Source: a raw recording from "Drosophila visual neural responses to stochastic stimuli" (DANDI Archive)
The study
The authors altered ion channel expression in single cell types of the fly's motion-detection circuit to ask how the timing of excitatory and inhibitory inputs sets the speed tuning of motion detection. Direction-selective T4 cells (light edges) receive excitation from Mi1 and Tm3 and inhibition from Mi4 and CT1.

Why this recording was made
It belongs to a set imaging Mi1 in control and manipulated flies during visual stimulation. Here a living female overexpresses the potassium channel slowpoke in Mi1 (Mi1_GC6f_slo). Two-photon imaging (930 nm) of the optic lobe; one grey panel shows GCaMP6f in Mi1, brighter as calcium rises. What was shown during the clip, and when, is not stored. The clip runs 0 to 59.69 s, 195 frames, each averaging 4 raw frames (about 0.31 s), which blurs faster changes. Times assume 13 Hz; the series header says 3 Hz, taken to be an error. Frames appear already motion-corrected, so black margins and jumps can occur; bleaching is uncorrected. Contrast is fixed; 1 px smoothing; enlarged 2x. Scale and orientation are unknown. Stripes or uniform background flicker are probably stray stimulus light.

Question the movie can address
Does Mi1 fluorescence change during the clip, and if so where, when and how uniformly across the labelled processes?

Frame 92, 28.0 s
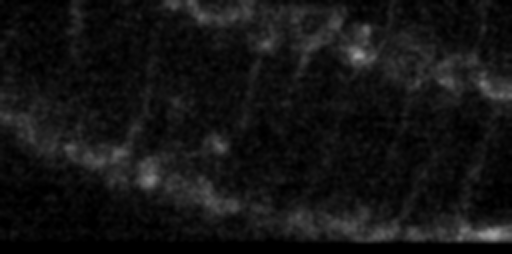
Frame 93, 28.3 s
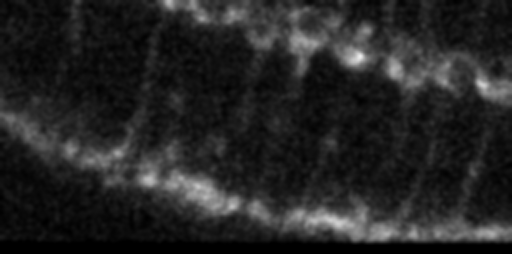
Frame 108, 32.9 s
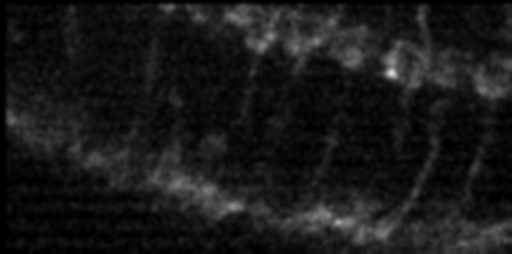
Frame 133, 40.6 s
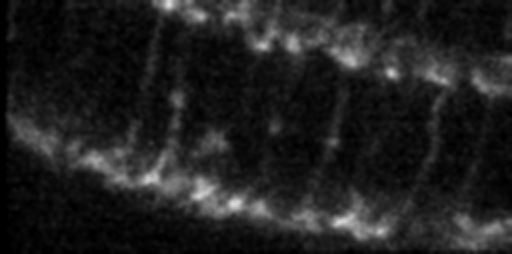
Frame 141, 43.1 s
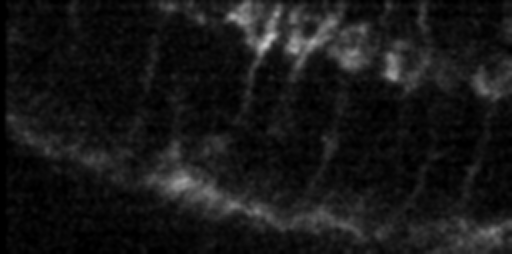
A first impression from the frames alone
The tissue seems to follow a one-way loop through space, not a back-and-forth depth oscillation. From about 25 s, sampled views recur in the same order for three cycles. The forked upper arbors with the stump (25.5, 35.7, 44.3 s) give way to a view with clear second and fourth arbor neurites (27.1, 37.2, 45.8 s). Next come the isolated patch and the neurite with swelling and foot (30.5, 40.9, 49.2 s), then a view with the branched neurite (32.3, 42.5, 51.1 s), then the forks again. Pure movement along one axis should show intermediate views in reverse order on the way back; here the outgoing and returning intermediates look different. The motion-correction margin also shifts in step: it lies on the lower-band side soon after the fork view and tends to the opposite side as the forks return (25.5, 32.9, 35.7 s). In-plane shift and depth therefore seem out of phase. Earlier cycles (13.5, 20.3 s) fit less well. A slow loop of about 10 s could come from muscle, gut, haemolymph pumping or stimulus-evoked behaviour (all guesses). The practical gain is that frames should be matched on cycle phase, not on depth alone, before reading calcium.

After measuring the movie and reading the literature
Fly brain drifts in a loop, once backwards
In one recording from one fly, the imaged piece of brain shifts every 6 to 10 seconds and returns by a different path from the one it left by; the last four rounds run in the same direction, while one earlier round appears to run the other way.

What cannot be tested comes first. There is no depth stack, body video or stimulus record, so the nature of the second motion component and its driver stay open. The clip is 780 of 11,576 raw frames of one fly; how the rest behaves is unknown.

Within the clip, the Mi1 sheet passes through a recurring set of views every 6 to 10 s. In 4 of 4 cycles after about 23 s (11 of 11 transitions) the forked-arbor view gives way to the view with a wide lower margin, then the patch-and-foot view, then the forks. Thresholds do not matter, and clustering without the margin agrees. Out and return intermediates differ: same-leg correlation 0.733, opposite-leg 0.660, p = 0.009; with brightness matched the difference is 0.098, p = 0.0075. In the reader's own window, from 25 s, p is about 0.03. The shift lags the main view change by about 2 s. Fork and patch views share almost the same in-plane offset, so shift and view are separate variables. The upper band also slides sideways against the lower, which whole-field brightness change would not readily produce.

'One-way' is wrong for the clip as a whole. One cycle, at about 10-18 s, runs backwards: view order, loop area with brightness regressed out (+1.46 against four negative values) and the slide's lag all switch. One geometry-only loop does not switch, so I call this reversal probable, from one event. Whole-clip leg tests are null or marginal, as mixed directions would give, but that is not independent proof.

None of the 5 other movies shows such a loop at comparable size. A second slowpoke fly oscillates similarly but retraces one arc; a third has mixed directions. Two movies, one of them a control without vertical shift, show tiny leg effects (0.005 and 0.007), so embedding loops alone deserve caution. The loop is thus a property of this recording, not of the genotype or preparation.

The best account is real tissue motion in at least two components, usually out of phase. Four-frame averaging (0.31 s) is too short to create it; motion correction supplies the margins but not the differing neurites. Path hysteresis is known, as in breathing liver; depth artefacts in two-photon imaging are well described. The source paper could not be opened. Practically: match frames by full view similarity, not by one depth coordinate, and not by cycle phase alone, because direction may change.

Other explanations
(a) Motion along one axis, out and back: predicts a retraced arc. rec_15982956 shows this under the same code; the main movie does not after 21 s. For it: whole-clip leg tests are null or marginal. About 8 %.
(b) Calcium alone: for it, the control movie without vertical shift gives same-signed minor loops (PC1xPC3, 5 of 5) and a small leg effect (0.005), so embedding loops alone are weak. Against: the effect here is about 15 times larger, survives brightness matching and regression, and accompanies band sliding. Brightness nearly doubles between frames 92 and 93 with the margin unchanged. Local, column-by-column calcium is not removed by global brightness matching. About 7 % as sole cause; likely as contributor.
(c) Motion-correction artefact: margins are the correction's own output, possibly biased by view content. Against: mean residual mismatch about 0.6 raw px and neurites present differ. About 5 %.
(d) Averaging 4 raw frames: 0.31 s against legs of 1-4 s; a blend of the two extremes would lie on the chord between them, but the legs lie on opposite sides. Under 3 %.
(e) Rig drift or pump: a subtype of real motion, not excluded; the irregular period (6.2-10.2 s) argues against a regular pump.

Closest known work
Nearest opened: PMC11005968 (passages): liver segments follow hysteresis curves in breathing, so out and return paths differ and the two extremes do not describe the motion. Same kind of loop; differs in organ, species, driver and method. Left as new here: a slow loop in one fly optic lobe, with one probable reversal of direction.
PMC7318612 (passages opened): z-motion mimics activity in mouse two-photon imaging and is corrected by matching frames to a reference volume. Same practical problem; no loop in the passages read.
PMC12214772 (passages opened): fly larval nervous system translates, rotates and deforms while crawling. Multi-component motion; larva, freely moving; no slow loop in the passages read.
PMC7187339 (passages opened): review of in-plane and axial artefacts in small animals; no hit for hysteresis or Drosophila.
Leads not opened: PMC5363830 (adult fly crop contractions), PMC2944847 (mosquito heart reversal and abdominal contraction).

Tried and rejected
Whole-clip peak-defined leg test: null. Phase-surrogate area test: p = 0.30 for PC1 v PC2; it treats any steady lag between two rhythmic signals as chance, so it answers a different question, but it is not support. Tile components with translation removed: PC1x3 negative in 6 of 7 windows on an axis holding 4.6 % of tile variance, the other two pairs mostly mixed. Geometry-only loops do not confirm the reversal. Window 21-60 s was chosen after seeing the order; 25-60 s, the reader's own window, gives p = 0.03. With so few episodes the permutation p cannot go much below 0.008. Two planned searches on adult fly brain motion were refused because the budget was spent. My first draft said only one k-means version called the 20 s excursion out-and-back; both do.

